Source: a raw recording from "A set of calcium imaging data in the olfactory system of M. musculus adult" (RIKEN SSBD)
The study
In vivo two-photon GCaMP imaging of the adult mouse olfactory system, at sensory neuron cell bodies, their axon terminals in glomeruli, and mitral/tufted cells. The collection compares activity during nasal airflow (natural breathing, artificial sniffing or continuous flow) and during odors at several dilutions.

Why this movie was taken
It is one trial of a series, in a tracheotomized mouse with GCaMP3 (brighter when calcium rises) in mitral/tufted cells, probably their dendrites in glomeruli (inferred). Odor: valeraldehyde 1:100 (inferred from the file label), for 12 s; artificial sniffing, one cycle per 0.6 s (inferred). Stimulus times were not recorded; onset near 55 s is inferred from sampled trials of the series. Both panels show the same 410 x 24 µm strip, 0.66 µm per pixel (enlarged 3x). Top: fluorescence in gray, lightly smoothed. Bottom: dF/F against the mean of 48-53 s, 4 µm blur: black no change; red, yellow, white increases (+30, +80, +150% or more); blue, cyan decreases (-25, -50%). Frames are 0.104 s apart, each the mean of 3 scans, covering 48.0-75.8 s of an 81 s recording. Motion and bleaching are not corrected; detector offset is not subtracted.

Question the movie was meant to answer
Does fluorescence in this strip change around the odor exposure or with the sniff cycle, and if so where and when?

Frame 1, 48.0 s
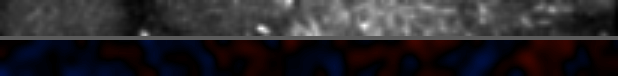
The strip probably crosses several glomeruli of the olfactory bulb, where mitral and tufted cells spread their dendritic tufts to receive input from the nose. From other work, sensory neurons expressing the same odorant receptor send their axons to the same few glomeruli and release glutamate there. This excites the tufts, calcium enters through glutamate receptors and voltage-gated channels, and GCaMP3 brightens. Local interneurons and granule cells inhibit the same cells, so an odor can excite some glomeruli and suppress others. Airflow itself can also drive sensory neurons, some of which respond to mechanical stimulation [PMC7378796]. Because the trachea is opened, nasal airflow is separated from the animal's breathing, and the artificial sniffs set its rhythm. The trial asks how valeraldehyde adds to, or overrides, any sniff-driven activity.

At present the network appears to be at its pre-odor baseline. Resting fluorescence is uneven: dim, diffuse territories lie on both sides of a dark gap, perhaps a vessel or a glomerular border, and beyond one of them is brighter neuropil with small, intense spots that may be dendrites or cell bodies. These differences mix GCaMP3 expression with resting calcium, so brightness alone does not mean activity. The dF/F map shows only faint, intermixed rises and falls, and no glomerulus-sized response. One frame cannot reveal sniff coupling.

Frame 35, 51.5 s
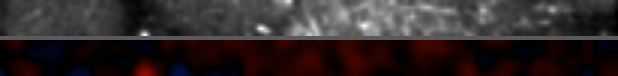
The mitral and tufted cells of the bright neuropil already follow the artificial sniffs, before any odor. Their calcium rises and falls by about 8% around its mean, cresting six times between 48.4 and 51.4 s, one crest per 0.6 s cycle. In other work, airflow without odor locks most sensory-axon glomeruli to the sniff [PMC7378796], so probably each sniff releases a pulse of glutamate here. The swing covers about 190 µm of neuropil, more than one glomerulus. The fine processes brighten and dim in place, so sideways movement does not explain it, though depth cannot be seen. The dim territories on both sides of the gap swing much less, by only 2-3%, slightly later in the cycle. Averaged over sniffs, no territory changes lastingly.

The small intense spot beside the dark gap, probably a dendrite or cell body, behaves differently. It brightens at 49.8 s, falls below baseline around 50.8 s and rises again at 51.5 s, without the sniff rhythm. Firing could do this, but the spot is cut by the strip's edge, so slight tissue movement or noise is the likelier explanation.

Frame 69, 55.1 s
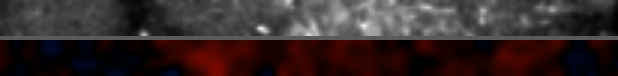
The dim neuropil between the dark gap and the bright territory may be starting to respond to the odor. At 55.0 s a continuous stretch about 60 µm long, roughly the width of a small glomerulus, brightens by about 8-12% and stays raised at 55.1 s, whereas its earlier sniff crests never passed about 6%. The territory across the gap stays flat or slightly low, so this is not a strip-wide shift in brightness. If it lasts, the likely cause is valeraldehyde-activated sensory axons releasing glutamate onto the tufts of one glomerulus. The timing fits the inferred onset near 55 s, but the rise coincides with a sniff crest, so a stronger sniff-driven input is not excluded.

Until then the bright neuropil simply keeps its sniff rhythm, swinging by about 8% each 0.6 s. Its rises at 54.4 and 55.0 s are two successive sniff crests, no higher than earlier ones, and are therefore not an odor response.

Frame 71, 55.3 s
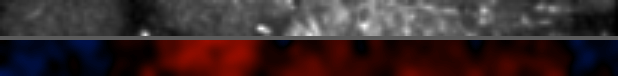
The mitral/tufted tufts in the dim neuropil beside the gap are probably taking up calcium as the odor response begins. Their signal stays above baseline throughout, though it weakens to about +6% at 55.2 s. By 55.3 s it reaches about +14%, twice its earlier sniff crests, and fills about 65 µm, ending near the gap on one side and the small intense spot on the other. A rise confined to one glomerulus-sized territory fits sensory axons of one receptor type exciting the tufts they share, rather than a strip-wide brightness change. It has lasted only 0.3 s, so one strong sniff-driven input remains possible.

The bright neuropil falls to about baseline at 55.2 s and rises again at 55.3 s. This continues its sniff rhythm, but the trough is shallower than the roughly 8% dips before it, so extra excitation may already be arriving there too. The dip in the dim territory falls in the same part of the cycle and is probably the same sniff trough. The territory across the gap lies about 3% below baseline, within its own sniff swing, so this is not suppression.

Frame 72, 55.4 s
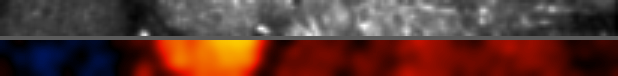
The mitral/tufted tufts beside the gap now respond strongly and nearly together. Within one 0.1 s frame, their GCaMP3 signal jumps from roughly +15% to about +50%, and to about +60% or more where it is strongest, far beyond their earlier sniff swings of a few percent. The whole territory, about 70 µm long, brightens while nearby spots barely move, so calcium entry explains this better than a focus shift. The slow start and abrupt climb suggest that sensory input has now driven the cells into a burst of firing. In other work, glutamate spillover and electrical coupling help tufts within one glomerulus fire together, and this probably helps here.

The response is strongest toward the side with the small intense spot, then falls off within about 10 µm, as expected at a glomerular border. Beyond it, the bright neuropil rises only to about +10-16%, but in its far half this already exceeds its highest pre-odor sniff crest of about 10%, so a weak odor response probably begins there in the same sniff. The territory across the gap stays slightly low. No ordinary sniff before this drove the main responder above about 6%, so valeraldehyde is the likely cause.

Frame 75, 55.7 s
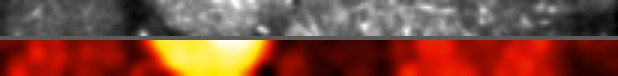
The tufts beside the gap keep taking up calcium, and the response now involves other territories too. The jump continues to about +80% by 55.5 s and then flattens near +100%, passing +150% at one side by 55.7 s. Probably the glutamate pulse of this sniff is ending, though a slow or nearly saturated sensor would flatten the rise as well. Nearby spots hold their positions, which argues against movement. The responding area narrows across the strip with a curved border, as expected if the strip cuts the side of a round glomerulus.

In the far half of the bright neuropil, two patches strengthen to about +25-30%, more than twice any pre-odor sniff crest, while the stretch nearer the main responder stays around +10%. The territory across the gap climbs steadily from slightly below baseline to about +20% by 55.7 s, also well above its earlier sniff crests of about 5%, so its earlier dip was not lasting suppression. These are probably weaker inputs driven by the same odor-laden sniff, arriving about 0.2 s later across the gap: in other work, glomeruli activated by the same odor start at different times after an inhalation [PMC8059884].

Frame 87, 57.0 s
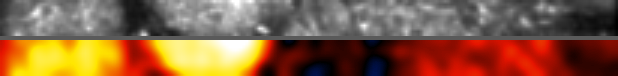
The mitral/tufted tufts across the gap now join with a strong response, about 0.8 s after the first glomerulus's jump. Their first, weak wave crests near +25% at 55.8 s and sags to about +17% at 56.0 s. With the next sniff they climb to about +60% by 56.3 s and near +80% by 56.4-56.5 s, with patches near +100%. The response therefore builds sniff by sniff, rather than smoothly. Probably their receptor needs more accumulated odor, or local inhibition delays their firing.

Sniffing paces every responding territory. The first glomerulus dips at 55.9 and 56.5 s and recovers each time, matching the 0.6 s cycle seen before the odor. The late territory crests at 56.4-56.5 s, sags at 56.7 s and recovers by 57.0 s, when the first is falling. This offset argues against shared movement and fits other work in which glomeruli respond with different delays after an inhalation.

The far bright neuropil crests near +40% at 56.1 and 56.6 s, about 0.1 s before the first glomerulus, and sinks to about +20% between. The stretch between them swings from about +20% to about baseline in the same rhythm; its low moments are sniff troughs, not inhibition.

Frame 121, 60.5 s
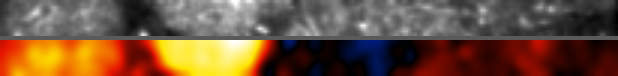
The mitral/tufted cells now answer every sniff while the odor is probably still present, and the answers slowly weaken. Each 0.6 s the first glomerulus swings by some 30-40 percentage points; its crests fall from about +125% to +110% and its troughs from about +83% to +70%. The tufts across the gap crest near +80% until 58.9 s, then near +70%. The far bright neuropil falls from crests near +35% to about +22%. All decline, so waning odor remains possible, but adaptation in the sensory neurons or growing inhibition, including GABA acting on their axon terminals, could do the same.

The territories keep a fixed order within the sniff. The bright neuropil crests first, the first glomerulus about 0.1 s later, and the tufts across the gap about 0.3 s after that, when the first is near its trough. This argues against shared movement. In other work, inhalation-linked input to different glomeruli varies in latency and duration [PMC8059884], and local inhibition could add to the delay.

In the bright neuropil beyond the main responder, a stretch about 35 µm wide swings between about +8% and -10% each sniff. Its average returns to the pre-odor level, so the odor leaves little net drive there, but clear suppression is not shown.

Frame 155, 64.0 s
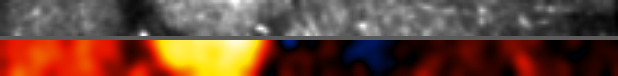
The mitral/tufted tufts on both sides of the gap keep losing calcium slowly while the odor is probably still present, the late responders proportionally more. Averaged over sniffs, the tufts across the gap fall from about +58% to +43%, and the first glomerulus from about +89% to +75%. This loss, over seconds, fits adaptation of the sensory neurons or growing inhibition better than odor offset. A modest fall in odor is not excluded: if the first glomerulus's receptors or GCaMP3 are near saturation, it would mainly show in the late responder. In other work, the glutamate input to glomeruli often adapts over successive inhalations of odor, more in some glomeruli than in others [PMC8059884].

The sniff rhythm continues unchanged beneath this decline, with the late responders still cresting about 0.3 s after the first glomerulus. The weakest stretch of bright neuropil goes on swinging between about +8% and -12% around an average within 2% of its pre-odor level, so inhibition there remains unproven. The far bright neuropil crests near +20% and sinks to about baseline between sniffs, averaging about +10% by 64.0 s; most of its remaining signal is now sniff-driven.

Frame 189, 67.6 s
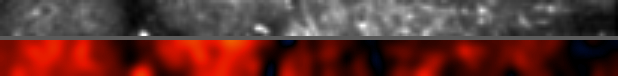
The mitral/tufted tufts of the first glomerulus abruptly lose most of their excess calcium, probably because valeraldehyde has been switched off. Their sniff crests stay near +90% through 66.9 s. The next crest, due at about 67.5 s, does not come: the signal falls from about +85% at 67.0 s to about +25% by 67.6 s, while the nearby small spots hold position. This comes about 12 s after the inferred onset, as expected for odor offset. The bright neuropil still crests at 67.4 s, so sniffing continues and what has gone is the odor drive. Probably the sensory axons release far less glutamate, firing collapses, and calcium is pumped out.

The tufts across the gap give one last crest near +47% at 67.2 s, in keeping with their delay within the sniff, then fall to about +24%, so the two territories are now similar.

Before offset, responses had settled. The tufts across the gap averaged about +42%, and the far bright neuropil about +10%, swinging from baseline to about +20% with each sniff. The weakest stretch also waxed and waned with the sniff, and its crest grows from about +8% to +12% at 67.4 s; release from weak inhibition or adaptation is possible but unproven.

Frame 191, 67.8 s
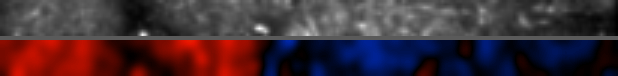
Calcium in the first glomerulus's mitral/tufted tufts keeps falling after the probable odor offset, from about +26% to +18%. The tufts across the gap slip from about +24% to a similar level. Both declines are gradual enough for GCaMP3 decay as calcium is cleared and firing subsides.

The bright neuropil falls at the same time for another reason: it enters the trough of its sniff rhythm. From a crest near +15% at 67.4 s it drops through about +11% to about 5% below baseline, and about 10% below in the stretch that responds least to the odor. The fall spreads over some 200 µm, well beyond one glomerulus, as did the earlier sniff troughs of similar depth. Probably sensory axons serving several glomeruli all release less glutamate between inhalations. Being below baseline need not mean inhibition, because the pre-odor reference averages over sniff crests and troughs. The fine structures dim without moving sideways, although a small airflow-locked change of depth could add to the fall.

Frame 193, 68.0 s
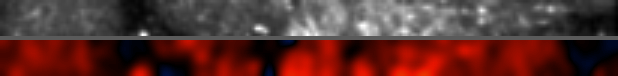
The mitral/tufted cells of the bright neuropil answer the next artificial sniff just after the likely odor offset. Their signal is about 2-7% below baseline at 67.9 s in most of the neuropil, then jumps to about +12-20% in the next frame across about 190 µm, including the stretch that responded least to odor. GCaMP3 can rise this fast, and the fine processes brighten in place. The crest follows the last one by about 0.6 s and is only slightly larger than it, so this is probably the continuing airflow-driven rhythm rather than a special burst at odor offset. The tufts in the first glomerulus and across the gap do not join, slipping to about +11-13% as calcium clears, so a strip-wide brightness change is unlikely.

The preceding dip was therefore a sniff trough, not lasting suppression. In the nearer bright neuropil the crest is about +20%, above the roughly +15% seen late in the odor, which could mean that its sniff-driven input is recovering from inhibition or adaptation.

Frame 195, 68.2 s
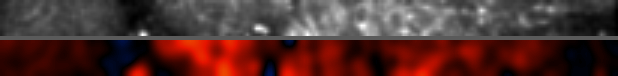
The mitral/tufted tufts of the first glomerulus take up calcium again after the probable odor offset. Their signal climbs from about +11% to +22% in 0.2 s, across the same territory that responded to the odor, while the small spots stay in place. Residual odor carried by the next artificial sniff probably re-excites its sensory axons, though airflow on a still depolarized glomerulus could also do this. Drive therefore dropped abruptly at offset but did not stop.

The tufts across the gap move the opposite way, falling from about +13% to +5%, as expected if their calcium is being cleared without comparable new input. The bright neuropil, which peaked about 0.1 s earlier, already fades to roughly +6-15%. These staggered changes argue against one shared focus shift. The first glomerulus again trails the bright neuropil by about 0.1 s, the order these territories kept in each sniff during the odor.

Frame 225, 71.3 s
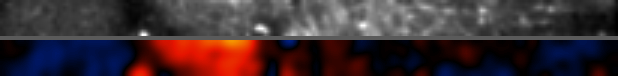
The mitral/tufted cells on the two sides of the gap part ways after the odor: the first glomerulus keeps a strong sniff rhythm, while the tufts across the gap lose theirs. The first glomerulus crests at about +35% by 68.8 s and at +32-34% on each sniff to 71.2 s, sinking to about +13-20% between. That swing is roughly three times larger than before the odor. Residual odor or lasting excitability of its tufts could raise each airflow-driven input.

The tufts across the gap fall through baseline near 68.8 s and settle about 6% below it by 70 s. Before the odor they swung by about 2% with each sniff; from 69 s any such swing is below 0.5%. Loss of the rhythm means that they have probably lost their small airflow drive, through adaptation of their sensory neurons or lingering inhibition, and losing that drive could itself lower their resting calcium. Bleaching or focus drift could lower the level, but would not readily abolish the rhythm.

The bright neuropil continues every 0.6 s between about +20% and 5% below baseline, about 0.1 s ahead of the first glomerulus. Different lags argue against one shared focus shift, though airflow-locked movement may add to the signal.

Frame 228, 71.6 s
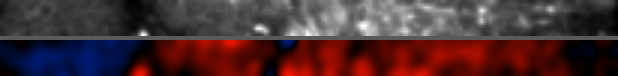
The bright-neuropil mitral/tufted cells complete another dip and rise as the artificial sniffs continue to pace them. Their signal falls to about 6% below baseline at 71.4 s, is mixed by 71.5 s, then reaches about +11-15% by 71.6 s across about 190 µm. Probably each inhalation excites sensory axons serving several glomeruli, mainly through airflow. The fine processes brighten in place, but airflow-locked focus movement could still add to the signal.

The first glomerulus again runs out of step, falling from about +28% to +13%, quickly at first and then more slowly. This fits calcium clearance between sniff-driven inputs.

The tufts across the gap stay about 6% low, with no sniff response, so their drive is probably still adapted or inhibited.

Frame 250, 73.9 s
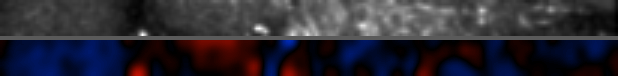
The mitral/tufted tufts of the bright neuropil keep following the artificial sniffs over several further cycles. Their GCaMP3 signal crests at about +16-20% near 72.3, 72.9 and 73.5 s and sinks to about 3-10% below baseline near 72.0, 72.6, 73.2 and 73.8 s, one crest and one trough per 0.6 s. Such regular spacing excludes random drift, though airflow-locked tissue movement could still contribute.

The first glomerulus follows the same rhythm about 0.1 s later. Its crests fall from about +24% at 71.8 s to about +20% on the later sniffs, and its troughs from about +13% to +5%, as expected if residual odor or after-activity fades beneath sniff-driven input.

The tufts across the gap stay about 7% low without pacing. Their steady level, with neighbors cycling on the same airflow, suggests that adaptation or lingering inhibition still blocks their small sniff response.

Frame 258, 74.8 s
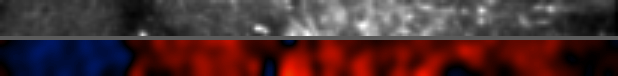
The mitral/tufted tufts of the bright neuropil go through two consecutive activity cycles. Their GCaMP3 signal jumps from near baseline to about +11-20% at 74.0-74.1 s, falls to about 7% below baseline by 74.4 s and is high again at 74.6-74.7 s, one 0.6 s cycle later. The first glomerulus follows about 0.1 s later, reaching roughly +13% at 74.2 and 74.8 s. Probably its sensory axons are driven later in each inhalation, or its tufts integrate input more slowly.

The neuropil loses about half its rise in 0.1 s, which is quick for GCaMP3, so airflow-locked movement may add to a real calcium rhythm, although sideways movement with the sniff is too small to see. Its troughs need not mean inhibition, because the pre-odor reference averages over sniff-driven activity.

The tufts across the gap stay about 7% low without a matching rhythm, so they probably receive little sniff-driven input now.

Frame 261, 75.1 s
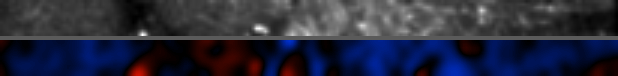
The bright-neuropil mitral/tufted tufts enter the next trough of the sniff-paced rhythm, probably because sensory axons release less glutamate between inhalations and calcium is cleared. Their GCaMP3 signal is already down to about +4-10% at 74.8 s, crosses baseline by 74.9 s and lies about 3-10% below it by 75.0-75.1 s. That is about 0.6 s after the previous trough, matching the sniff cycle. The fine processes dim in place; the fall is quick for GCaMP3, so airflow-locked movement may contribute.

The first glomerulus again lags: it holds near +13% through 74.8 s, then sinks to about baseline, except for a few patches. The delay argues against a single shared focus shift. Reaching near baseline between peaks suggests that residual odor or after-activity has largely faded, leaving mainly sniff-driven input.

The tufts across the gap stay about 7% low, still without pacing.

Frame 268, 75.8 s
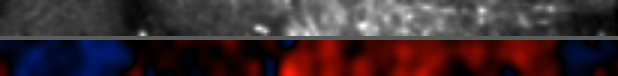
The mitral/tufted tufts of the bright neuropil complete one more full activity cycle, probably driven by one artificial sniff. Their calcium signal starts to rise at 75.1 s, peaks near +14-21% at 75.3 s, sinks to about 4% below baseline by 75.6-75.7 s and rises again at 75.8 s. Matching rising phases 0.6 s apart agree with the inferred sniff cycle, and the fine processes brighten in place. The signal again loses about half its rise in 0.1 s, so airflow-locked movement may add to it.

The first glomerulus peaks about 0.1 s later, near +14%, and returns almost to baseline, so its odor response has faded to a small, lagging sniff rhythm, still somewhat larger than before the odor. The tufts across the gap stay about 7% low and unpaced.

The recording therefore ends with the bright neuropil back to an airflow-driven rhythm somewhat stronger than the one it began with, while the tufts across the gap have not recovered even the weak rhythm they had before the odor.

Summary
Mitral and tufted cells receive glutamate from sensory axons in glomeruli, and GCaMP3 reports the calcium that follows. From the first second, before the odor, the bright neuropil rose and fell by about 8% with each 0.6 s artificial sniff; the dim territories on either side of the dark gap did so by only 2-3%. At about 55.0 s tufts in one glomerulus-sized territory beside the gap began to brighten, then jumped at 55.4 s and passed +150% in places by 55.7 s. Tufts across the gap responded weakly to that sniff and strongly to the next, at about 56.3 s. During the probable odor period every responding territory cycled with the sniff in a fixed order: bright neuropil first, the first glomerulus about 0.1 s later, the tufts across the gap about 0.4 s after the neuropil. Between about 57-60 and 63-67 s, sniff-averaged responses fell from about +100% to +75% in the first glomerulus and from about +70% to +43% across the gap, probably through adaptation, inhibition or waning odor. Between 66.9 and 67.6 s the first glomerulus lost most of its signal, as expected at odor offset. Afterwards the bright neuropil kept its rhythm, between about +20% and 5-10% below baseline. The first glomerulus followed with a slowly fading rhythm, while the tufts across the gap settled about 6-7% low and lost theirs.

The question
The movie answers this: fluorescence changes both around the odor exposure and with the sniff cycle. The first territory responds from 55.0-55.4 s and collapses by 67.6 s; the one across the gap responds from about 55.6 s, strongly after 56.3 s. The far bright neuropil gains a weaker response from 55.4 s, cresting near +40% at 56.1 s. Three other trials of the same odor show the same territories and order, with the strong response across the gap following the first glomerulus by about 0.4-0.85 s. Valeraldehyde is the likely cause, but stimulus times were not recorded and no trial without odor was available. The sniff rhythm runs before, during and after the odor, always near 0.6 s. It is not a simple movement effect: fine structures shift sideways by less than 0.1 µm with the sniff, territories peak at different phases, and one territory loses the rhythm while its neighbors keep it. A small airflow-locked change of depth may still add to it.

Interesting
1. Neighboring glomeruli responded up to about 0.85 s apart, and the later one also peaked about 0.3 s later within every sniff. Lower receptor sensitivity or delayed inhibition could explain both. I am confident of the order, which repeats in all four trials, but not the cause. Dilution series, imaging of the sensory axon terminals and GABA receptor blockade would help separate these. In other work, inhalation-linked glutamate input itself differs in timing between glomeruli [PMC8059884], so input alone may suffice.

2. The bright neuropil responded weakly to odor but cycled with airflow throughout. Its swing grew only modestly, from about 8% before the odor to 10% after it, whereas the first glomerulus's swing was about three times larger just after the odor than before. Its stretch nearest the first glomerulus showed almost no net odor response and no clear suppression. Recorded airflow, a calcium-insensitive dye and continuous flow would test how much is mechanosensory drive and how much movement.

3. Tufts across the gap were weakly paced by sniffs before the odor, but after it had no measurable rhythm and stayed 6-7% low. The same loss of rhythm and a 2-5% undershoot appear in the three other trials. Lingering adaptation or inhibition that removes their airflow drive fits both facts. I have moderate confidence in this, because bleaching or focus drift could lower the level but would not readily abolish the rhythm. Longer recordings, no-odor trials and GABA receptor blockade would test it.

